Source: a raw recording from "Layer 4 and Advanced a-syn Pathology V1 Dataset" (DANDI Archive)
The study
Alpha-synuclein preformed fibrils, which seed Lewy-like aggregates, were injected into mouse primary visual cortex (V1). Neuronal calcium was then imaged there in vivo, in layer 4 at 3-6 months and in another mouse line at an advanced stage.

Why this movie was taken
It is one of many recordings collected to follow V1 activity after injection, in visual stimulation and spontaneous runs. This is live Scnn1a-Cre:GCaMP8s mouse 1305, 3 months after injection; the file does not say whether it received fibrils or was a control. The run is labelled DG, read as drifting gratings; stimulus times are not stored. Two-photon imaging of GCaMP8s, targeted mainly to layer 4 excitatory neurons; it brightens when they fire and does not label aggregates. Left: fluorescence, fixed contrast. Right: same field, dF/F against each pixel's 30th percentile in this clip, 0% (black) to +96% (white); fine speckle is noise, embossed edges are tissue motion. Imaged at 10 Hz, 4 raw frames averaged per frame (0.4 s); 150 frames, 0 to 59.6 s, an excerpt (raw frames 473-1072 of 1500). Rigidly aligned, smoothed and downsized; spatial scale and depth not given; picture may be rotated or mirrored.

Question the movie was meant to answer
Which cells, if any, change in fluorescence during the run, when, and how are any changes distributed over the field and in time?

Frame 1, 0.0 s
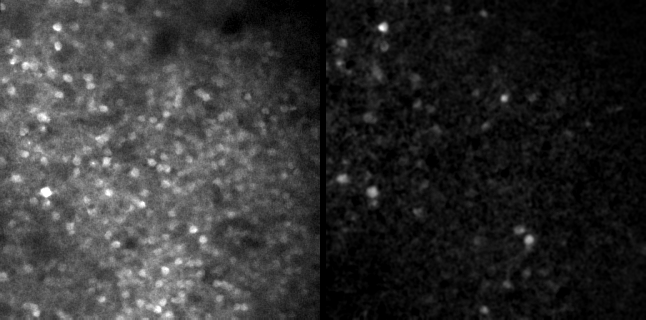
The layer 4 excitatory neurons of this V1 take in visual drive from the thalamus, amplify it through recurrent connections and pass it mainly to layer 2/3. When one fires, calcium enters through voltage-gated channels and GCaMP8s brightens, with a rise faster than the 0.4 s frames and a slower decay, so each signal is a smoothed trace of recent spiking. Hundreds of small, densely packed somata express the sensor amid a diffuse glow, probably from dendrites, axons and out-of-focus cells; the dark gaps are probably blood vessels. In mouse V1, orientation preference is mixed cell by cell, so a grating should recruit scattered neurons rather than a patch. The study asks whether seeded alpha-synuclein alters such activity, but this animal's treatment is unknown and aggregates are unlabelled.

At this moment the network is sparsely active. Roughly a dozen somata stand clearly above their own baseline, including a close pair in the lower part of the field, with several weaker ones, while most neurons and the surrounding neuropil stay near baseline. The brightest resting soma is also elevated, but many other bright cells are not, so resting brightness, which also depends on expression, does not by itself report firing. Whether a grating is on is unknown, so these may be evoked or spontaneous events.

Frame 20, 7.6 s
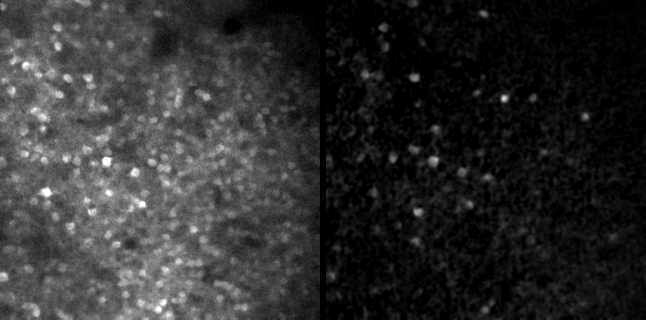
The layer 4 network keeps a similar, sparse level of activity but changes which neurons carry it. The lower close pair declines, one member rallying near 4.8 s before both approach baseline, and the strongly active soma near the upper edge dims late. A scattered set in the middle of the field takes over, with onsets spread over seconds rather than synchronous. After gratings end, GCaMP8s in V1 falls by half in a median of about 0.14 s (PMC10060165), so signals lasting this long probably reflect continued firing.

Individual time courses differ. One upper-row soma stays elevated throughout, a near neighbour flashes at 1.2 to 2.0 s and again around 5.6 s, and the brightest resting soma fires in repeated short episodes, peaking near 1.6 and 5.2 s and falling between and after them. Staggered turnover would fit gratings recruiting differently tuned cells, but spontaneous or behavioural-state activity could do the same.

The diffuse background also rises at 1.2 s and drops at 2.4 and 6.4 s; because cells and surroundings dim together, depth motion may contribute, so I would not call this neuropil activation.

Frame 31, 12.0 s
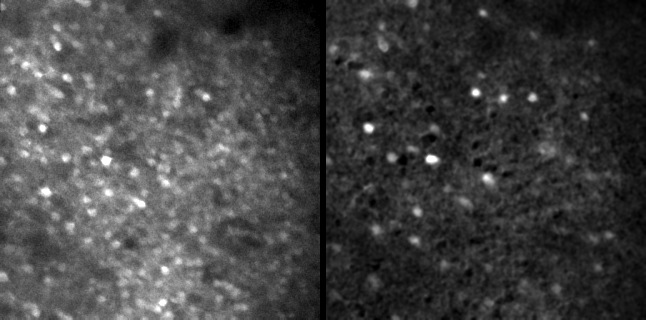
The layer 4 ensemble becomes more strongly active while staying sparse, as a few scattered neurons raise their firing at different times. One neuron on the left switches on between 8.4 and 9.2 s and stays high through 12.0 s, while the large cell below it, the brightest at rest, begins another of its short episodes by 9.2 s and is nearly back to baseline by 11.2 s. Between them, a modestly active neuron jumps within 0.4 s, by 9.6 s, then declines over about 2 s. In the upper row, one neuron strengthens by 9.2 s and another by 10.4 s, and both persist. A second bright-at-rest soma, nearer mid-field, dips, then rises strongly by 11.2 s.

This mix of brief and sustained responses probably reflects cell-specific input, perhaps including grating drive, rather than a synchronous network burst.

At 12.0 s the tissue shifts, smearing somata and leaving dark spots beside cells, so the diffuse rise and final dimming of some neurons are not reliable activity changes.

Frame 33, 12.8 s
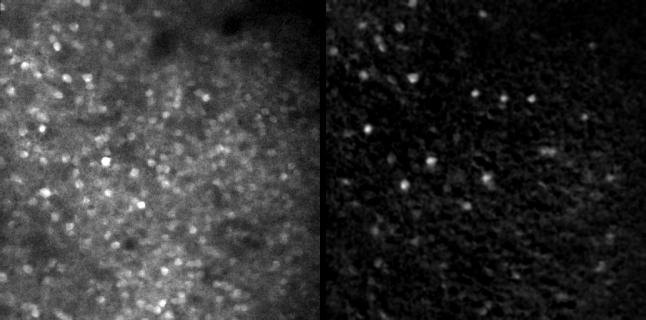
The layer 4 network keeps most of its active ensemble and probably adds two neurons. One in the upper left switches on by 12.4 s and stays high. Another, below and to the left of the second bright-at-rest soma, is faint at 12.4 s and clear by 12.8 s. Both brighten while the field as a whole dims, so new spiking is the likelier cause. Their staggered onsets again suggest that each cell crosses threshold on its own balance of thalamic and recurrent input, not in a shared burst.

The left neuron active since about 9.2 s, the second bright-at-rest soma and the upper row stay above baseline, so their firing probably continues. Their weaker signal is not good evidence of slowing, because the surroundings fall with them. As the smear at 12.0 s clears, some small somata sharpen in the upper left and others fade lower down. This fits a slight change in focal depth, which could also contribute to the apparent onsets.

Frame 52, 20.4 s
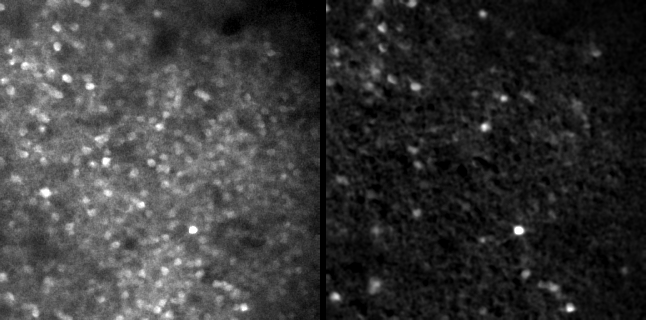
The layer 4 network loses much of its active ensemble, then rebuilds one with partly old and partly new members. The left neuron, the second bright-at-rest soma and the cell below it fade between 12.8 and 16.8 s, so their sustained firing has probably ended. A neuron near the right edge is bright at 14.0 s and near baseline by 16.8 s, whereas the large, bright-at-rest cell has another episode, up by 15.2 s and mostly over by 19.2 s.

From 18.0 to 19.2 s about a dozen scattered neurons rise close together, several of them active in the first 12 s; this is the most coordinated recruitment so far. The strongest is a lower-middle neuron, a member of the close pair active at 0.0 s: quiet at 18.0 s, intense by 19.2 s and still so at 20.4 s, probably a burst of many spikes. A mid-field neuron instead strengthens gradually from about 15.2 s. Such recurrence fits repeated input or a change of brain state, and does not by itself show grating tuning.

The field-wide dip at 15.2 s and diffuse rise at 18.0 s may reflect depth motion; some upper-left changes at 20.4 s, with tissue edges embossed, are similarly uncertain.

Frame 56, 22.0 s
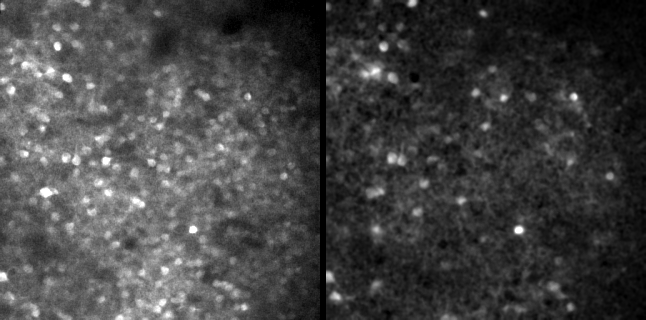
The layer 4 network recruits new neurons one after another while its strongest member keeps firing. The lower-middle neuron stays intense throughout, now almost 3 s after it came on, so its burst has become sustained firing. The large, bright-at-rest cell begins another short episode by 21.2 s, together with signal at its flank that may be a neighbour. A neuron toward the upper right also switches on by 21.2 s and persists. Two adjacent neurons left of the second bright-at-rest soma are faint at 21.6 s and clear by 22.0 s, perhaps through shared input.

Others withdraw: the mid-field neuron weakens gradually, and a cell beside it is active only from about 20.8 to 21.6 s. Staggered entry and exit again argue against a network burst.

The diffuse background rises from 21.6 s. The upper-left cluster brightens at 22.0 s as a dark spot opens nearby, so depth motion may contribute there and slightly inflate the latest onsets.

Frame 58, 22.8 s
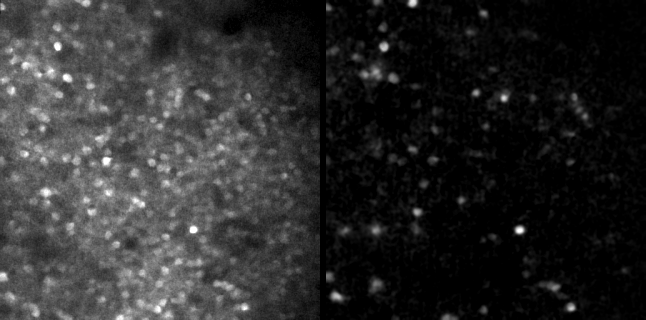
The layer 4 network sheds several briefly active neurons while a smaller set keeps firing. The large, bright-at-rest cell and the neuron near the right edge lose about half their signal by 22.4 s, before the steep field-wide drop at 22.8 s, so these cells probably stopped spiking and their GCaMP8s signal decayed. The adjacent pair left of the second bright-at-rest soma loses only about a third by 22.4 s and is faint by 22.8 s, when the whole field falls, so its ending is less certain; the pair's short joint episode still allows shared input.

The lower-middle neuron remains intense, now for more than 3 s, and a neuron to its left strengthens at 22.4 s and stays high as its surroundings darken, so its rise is probably real firing. The upper-right neuron weakens, but a short chain of signal beside it persists, perhaps a dendrite or small neighbouring cells.

The diffuse background falls almost everywhere at 22.8 s as the upper-left dark spot disappears, so depth motion probably contributes, and this is not evidence of network silencing.

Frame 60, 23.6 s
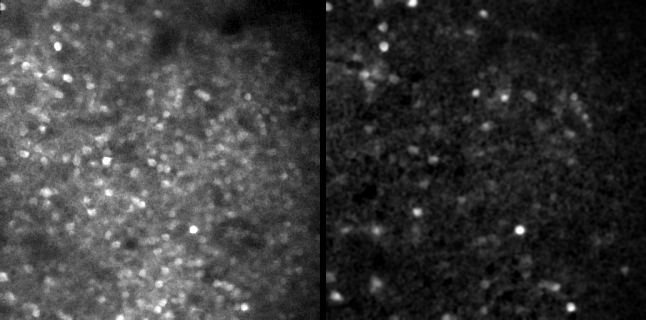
The layer 4 network changes little: the neurons already firing persist through a field-wide dip and recovery. The lower-middle neuron stays intense, now for more than 4 s, and the neuron to its left and the upper-row pair also stay clearly above baseline. GCaMP8s would have decayed well within that time, so continued spiking is the likely explanation.

Turnover is modest. A weakly active mid-field neuron between the two sustained cells fades by 23.2 s, before the background rises, so its spiking has probably ended. Two neurons near the upper row become clearer at 23.6 s, but the whole field brightens with them, so their recruitment is only tentative.

The diffuse background largely recovers within 0.8 s of its fall, which supports the view that the network was not silenced. Dark spots open in the upper left and beside the large, bright-at-rest cell, so tissue motion probably contributes, although a small real neuropil rise cannot be excluded. The dimming of one upper-left neuron is therefore uncertain too.

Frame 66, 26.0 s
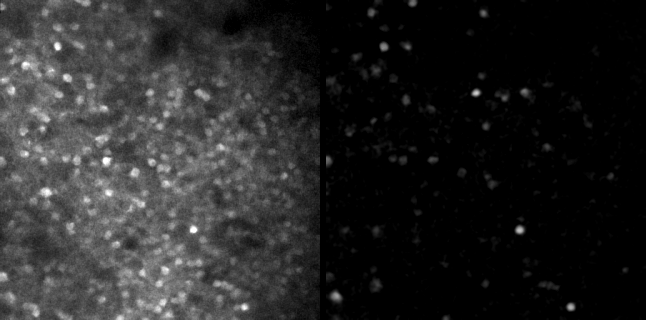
The layer 4 network hands activity from cell to cell over 2.4 s, most clearly in the upper row. There the right member of the existing pair fades by 25.6 s as the left one strengthens, and a third neuron farther right switches on at 25.2 s and persists. The second bright-at-rest soma rises again at about 24.0 to 25.2 s, then declines. Just below and to its right, a small group appears by 24.4 s and remains detectable. The adjacent pair to its left returns weakly and out of step, the left member near 24.8 s and the right until about 26.0 s. Staggered episodes among neighbours fit cell-specific input and mixed tuning, without showing that gratings caused them.

The lower-middle neuron stays intense until about 25.2 s, roughly 6 s in all, and is still active at 26.0 s. The neuron to its left fades progressively from 24.4 s, before the field dims, so its firing is probably declining.

At 25.6 s, and steeply at 26.0 s, the diffuse background falls as the upper-left dark spots clear. Depth motion probably contributes, so the late dimming does not establish reduced firing, and some faint upper-left newcomers remain uncertain.

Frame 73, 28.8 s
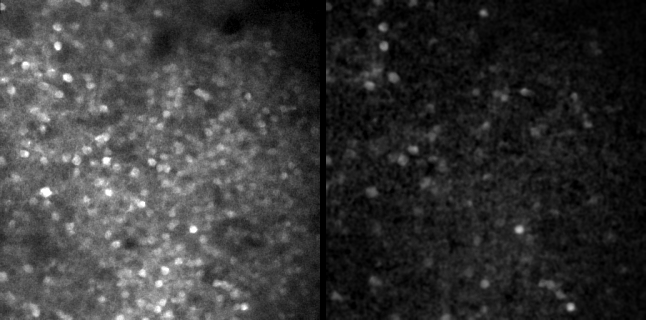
The layer 4 network replaces part of its ensemble while its longest-firing neuron stays active. The lower-middle neuron weakens at 26.8 s with the whole field but never drops to baseline and is strong again at 28.8 s, so its firing has probably lasted more than 9 s. A lower-right neuron also persists.

The left upper-row neuron fades from 26.4 to 27.2 s, and a lower-left neuron and the second bright-at-rest soma also decline. None recovers as the background rises, so their spiking has probably slowed or stopped. The large, bright-at-rest cell starts another episode by 28.4 s. Two neurons left of the second bright-at-rest soma strengthen from 28.0 to 28.8 s. One is the right member of the earlier pair, but the other is a different cell above it, and the left member stays weak; this repeat therefore does not support shared input to the pair.

Several upper-left neurons also brighten, but background rises with them and dark spots appear beside some cells. Motion may inflate these onsets; a real neuropil increase remains possible.

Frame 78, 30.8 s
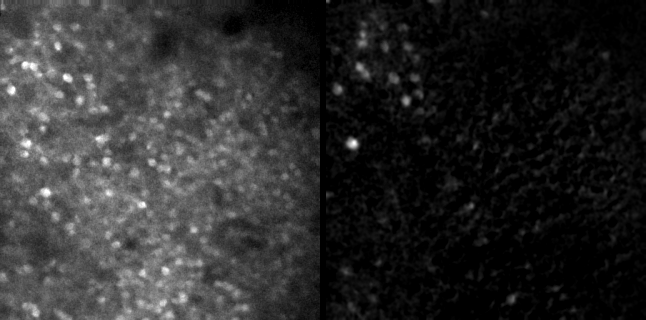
The layer 4 network replaces almost its whole active ensemble within about 1.5 s, the sharpest turnover so far. The fifteen neurons most active before 29 s fall on average from about 31% to 9% above their surroundings between 28.8 and 30.4 s, while nine others rise from near zero to about 36%. The lower-middle neuron drops sharply by 29.2 s and is faint at 29.6 s, ending about 10 s of probable sustained spiking. The lower-right neuron and the two cells left of the second bright-at-rest soma also fade. The large, bright-at-rest cell peaks at 29.6 s and weakens by 30.4 s.

The clearest newcomers are in the upper left, with staggered onsets: one strengthens by 29.6 s, another switches on at 30.0 s and two more at 30.4 s. A neuron at the left, active from 29.2 s, dips and then surges at 30.4 s, staying intense as the field darkens at 30.8 s, which favours real spiking.

So compact a changeover suggests a common cause, such as a new stimulus or a change of state. Embossed tissue at 29.2 and 30.8 s shows that the animal also moved, and uneven depth motion may exaggerate the regional contrast.

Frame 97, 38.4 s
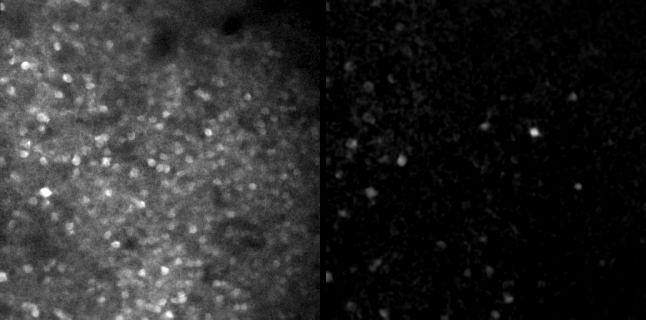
The layer 4 network lets its upper-left group fall quiet and shifts its strongest activity to two neurons right of centre. The upper-left cells fade gradually from 32.0 s and most are near baseline by 34.4 s; the left neuron that surged at 30.4 s is much weaker by 32.0 s, so its burst was probably brief. Both right-of-centre neurons switch on together, from near baseline at 32.8 s to strong at 33.2 s, and neurons at the left and lower edges rise in the same 0.4 s frame. The upper right-of-centre cell stays strong through 38.4 s, over 5 s, while the lower one weakens by then. They keep signal as the background drops at 34.4 s, which favours continued spiking in each cell.

Others join separately: a left neuron appears by 36.0 s and fades, the large, bright-at-rest cell has episodes near 35.6 and 37.6 s, and the right member of the earlier adjacent pair fires without its partner by 37.2 s. The near-simultaneous start at 33.2 s suggests a shared drive, but one joint onset is weak evidence.

At 33.2 s the background also rises mainly outside the upper left, with streaked tissue edges. This fits uneven motion, so the upper-left fading may partly reflect focus.

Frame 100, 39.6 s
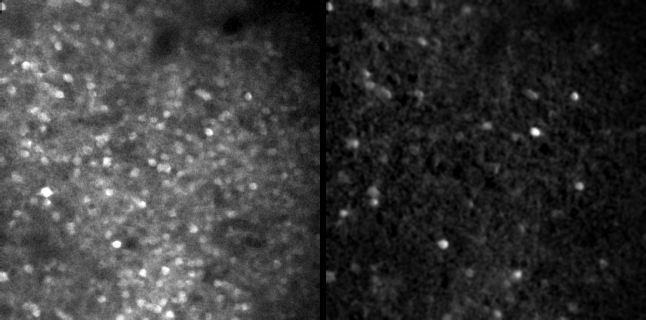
The layer 4 network swaps a few members of its sparse ensemble while the upper right-of-centre neuron keeps firing, now for more than 6 s. The left neuron that came on by 37.2 s halves by 38.8 s and is faint at 39.2 s, so its spiking has probably stopped. A neuron in the lower middle appears by 38.8 s and persists. A bright-at-rest soma beside a small dark gap, lower left of centre, is quiet at 38.8 s, clearly on at 39.2 s and intense at 39.6 s, which suggests a burst. A small cell just below the brightest resting soma also joins by 38.8 s, and an upper-right neuron strengthens by 39.2 s.

These changes begin while the background is low, which favours real spiking in individual cells. The lower right-of-centre neuron persists, so its earlier weakening was not an end to firing.

At 39.6 s the diffuse background jumps and upper-left somata streak; motion may explain this and inflate the final increases.

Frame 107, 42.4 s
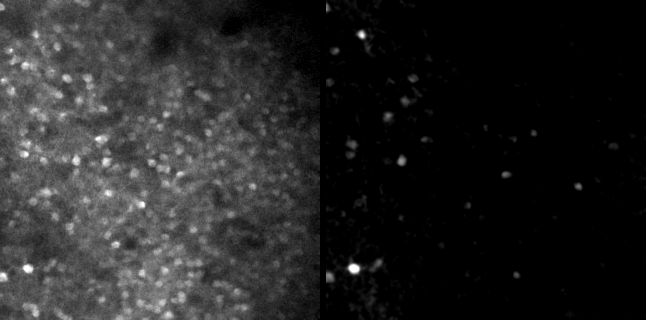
The layer 4 network ends several firing episodes and starts others at different times. The neuron beside the small dark gap falls by 40.0 s and is faint at 40.4 s, while the background is high, so its burst was real but lasted only about 1 s. A left neuron surges at 40.0 s, stays intense through 41.6 s and then fades. The upper right-of-centre neuron weakens between 40.8 and 41.6 s, probably ending about 8 s of firing, while its lower counterpart persists; these separate endings weaken the shared-drive idea.

By 41.6 s an upper-left neuron and another left of centre have switched on. A lower-left neuron then jumps from faint to intense at 42.4 s, as its surroundings darken, which favours a strong burst.

The background falls steeply from 42.0 s. A bright-at-rest soma at the left dims below its usual level, so focal depth probably changed; weaker upper-left onsets are uncertain, and the network was not necessarily silenced.

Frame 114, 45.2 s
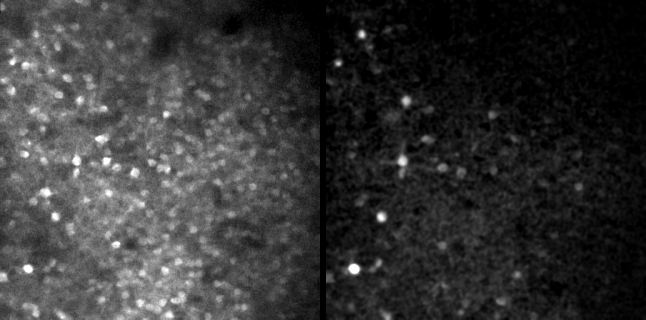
The layer 4 network keeps its lower-left neuron firing while another begins a strong episode above it. The lower-left cell stays intense for almost 3 s; GCaMP8s should have decayed well within that time, so its burst has probably become sustained firing. A smaller neighbour strengthens beside it from 43.2 s and weakens by 45.2 s. The neuron above is faint at 44.0 s, clear at 44.4 s as the background falls, and intense by 44.8 s, which favours real, escalating spiking.

Other episodes are short. The large, bright-at-rest cell switches on by 43.6 s and is largely off by 44.4 s. The neuron beside the small dark gap rises modestly at 44.8 s and fades even as the background climbs. Two mid-field neurons become faint by 44.4 s.

The background rises at 44.0 s, drops, then rises again to 45.2 s. The left-of-centre soma, the right member of the earlier pair, strengthens again by 45.2 s, when a thin process above it lights up too. The same process was visible when this neuron fired at 22.0 and 37.2 s, so it is probably the cell's dendrite rather than a motion streak. Motion may still inflate the faint mid-field and upper-left increases.

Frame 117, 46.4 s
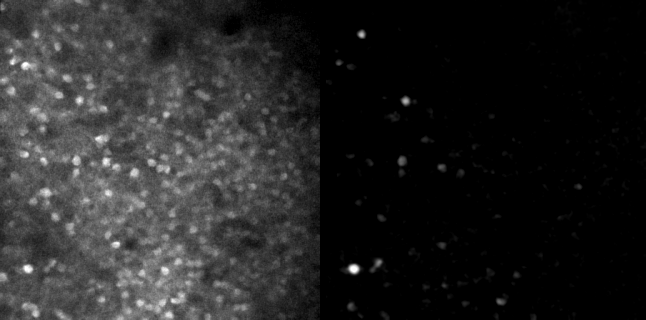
The layer 4 network contracts to a few persistent neurons as several others quieten. The lower-left neuron stays intense, now about 4 s after its onset, so its firing is probably continuing. The neuron above it is clearly weaker by 45.6 s, before the steepest background loss, and faint by 46.4 s, so its strong episode lasted only about 1 s and its spiking has probably slowed or stopped. The small neighbour beside the lower-left cell stays weak through 46.0 s, then strengthens at 46.4 s as its surroundings darken, which favours renewed spiking. Two upper-left neurons also remain well above baseline, making their activity more secure than that of the faint cells nearby.

The diffuse background falls steeply at 46.0 and 46.4 s. The left-of-centre soma keeps its thin process visible at 45.6 s, then dims by 46.4 s from about 60% to 35% above its surroundings. Its firing has therefore probably slowed but not stopped, beyond what the field-wide fall explains. The dimming of weaker mid-field cells cannot be read as network silencing.

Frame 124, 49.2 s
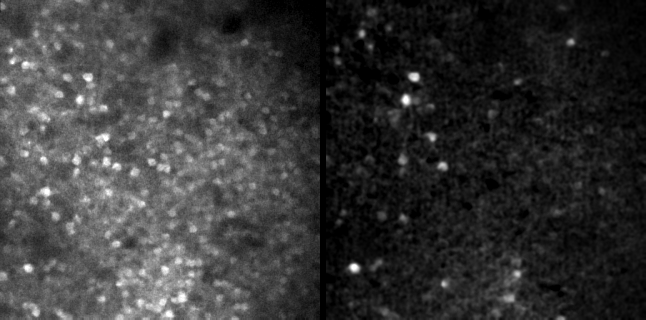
The layer 4 network keeps one long-firing neuron going while cells left of centre rejoin one by one. The lower-left neuron stays intense, now almost 7 s after its onset, so its spiking probably continues. Its small neighbour fades by 46.8 s. The uppermost active neuron in the upper left weakens through 48.4 s but partly recovers at 49.2 s, so its firing has slowed rather than ended.

One left-of-centre neuron strengthens gradually from 47.2 to 48.4 s, and a cell below it fades, then returns at 48.8 s. A lower-middle neuron becomes clear by 48.4 s and one at the upper right by 47.6 s. These mostly precede the field-wide rise, which favours real spiking. An upper-left neuron then jumps from near baseline to intense at 49.2 s, far more than its surroundings, suggesting a burst; the active cell just below it also strengthens.

The background jumps everywhere at 49.2 s as small dark spots open beside cells. Motion in depth probably contributes and may inflate these last increases, although a real neuropil rise remains possible.

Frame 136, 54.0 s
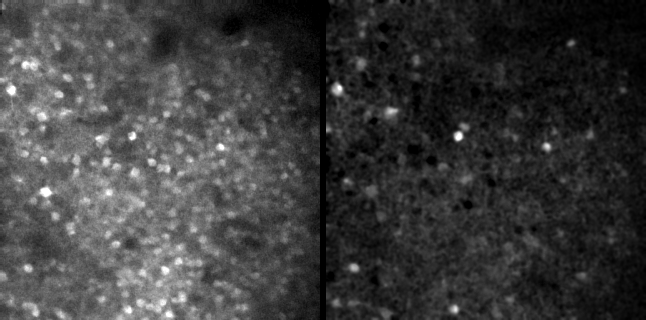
The layer 4 network ends its longest current firing episode and hands activity to a largely new set of neurons. The lower-left neuron stays intense through 53.2 s, then clearly weakens by 54.0 s, after roughly 11 s of probable sustained spiking. Of the upper-left pair, the neuron that burst at 49.2 s is nearly gone by 50.8 s, while the one below it lasts until about 52.4 s. The left-of-centre cells fade by 50.8 s and do not recover as the background rises. The upper-right neuron keeps firing, strongest around 51.6 s and weaker by 54.0 s.

Replacements come in two steps. A neuron above the lower-left cell peaks at 52.4 s and is off by 54.0 s, and by 53.2 s one right of centre and one at mid-field come on. Then at 54.0 s the mid-field cell's neighbour, a left-edge neuron and one at the lower edge become intense within a single 0.4 s frame. Adjacent but offset firing fits cell-specific input, whereas the joint step at 54.0 s also allows a common drive.

Many somata smear and fall below baseline from 50.8 to 53.2 s, so motion obscures weaker changes, including a broad upper-left signal. The intense newcomers far exceed their surroundings, favouring real bursts.

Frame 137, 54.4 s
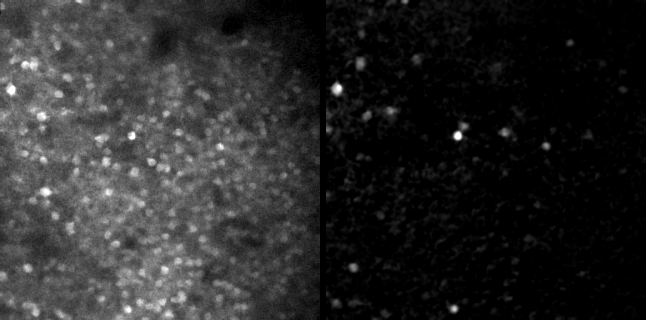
The layer 4 network keeps its strongest bursts going and adds a neuron or two as the rest of the field dims. The intense mid-field neuron and the one at the left edge hold their signal, and the mid-field cell's weaker neighbour also stays on, so all three probably keep spiking. A neuron between the mid-field pair and the right-of-centre cell is newly clear at 54.4 s. It brightens against a falling background, which favours real firing, although a change of focus could also reveal it. A small upper-left neuron appears in the same frame and is less certain.

The brighter upper-left cell just beside it weakens sharply, and the right-of-centre and lower-left neurons dim too. GCaMP8s can decay this much in 0.4 s, but the surroundings fall with them, so their slowing is only tentative.

The diffuse background drops to baseline or below almost everywhere within one frame, probably with depth motion contributing, so this does not establish that weaker cells fell silent.

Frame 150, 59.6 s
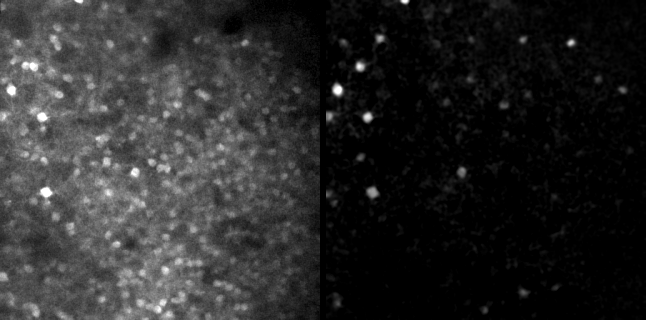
The layer 4 network ends the clip as sparsely active as it began, with firing now concentrated in a few left-sided neurons. The left-edge neuron stays active throughout, almost 6 s since it was first seen intense, so its spiking probably continues. The large, bright-at-rest cell starts another episode by 55.2 s, as the background falls, and this time sustains it, strongest at 57.2 to 57.6 s.

At mid-field, one neuron weakens, surges again at 56.8 s and is almost gone by 58.8 s, while a cell below it rises from 56.8 s, peaks near 58.0 s and outlasts it. Their overlap fits separately timed drive rather than a simple relay. The right-of-centre neurons and the long-firing lower-left cell fade without recovering.

An upper-left neuron strengthens by 57.2 s, and the one below the left-edge cell by 58.4 s despite a dark background, favouring real spiking. The upper-right neuron that has been active since about 48 s, never fully quiet, surges again at 59.2 s. Streaking at 56.0 s and background swings still suggest motion. Nothing here establishes grating tuning or an alpha-synuclein effect.

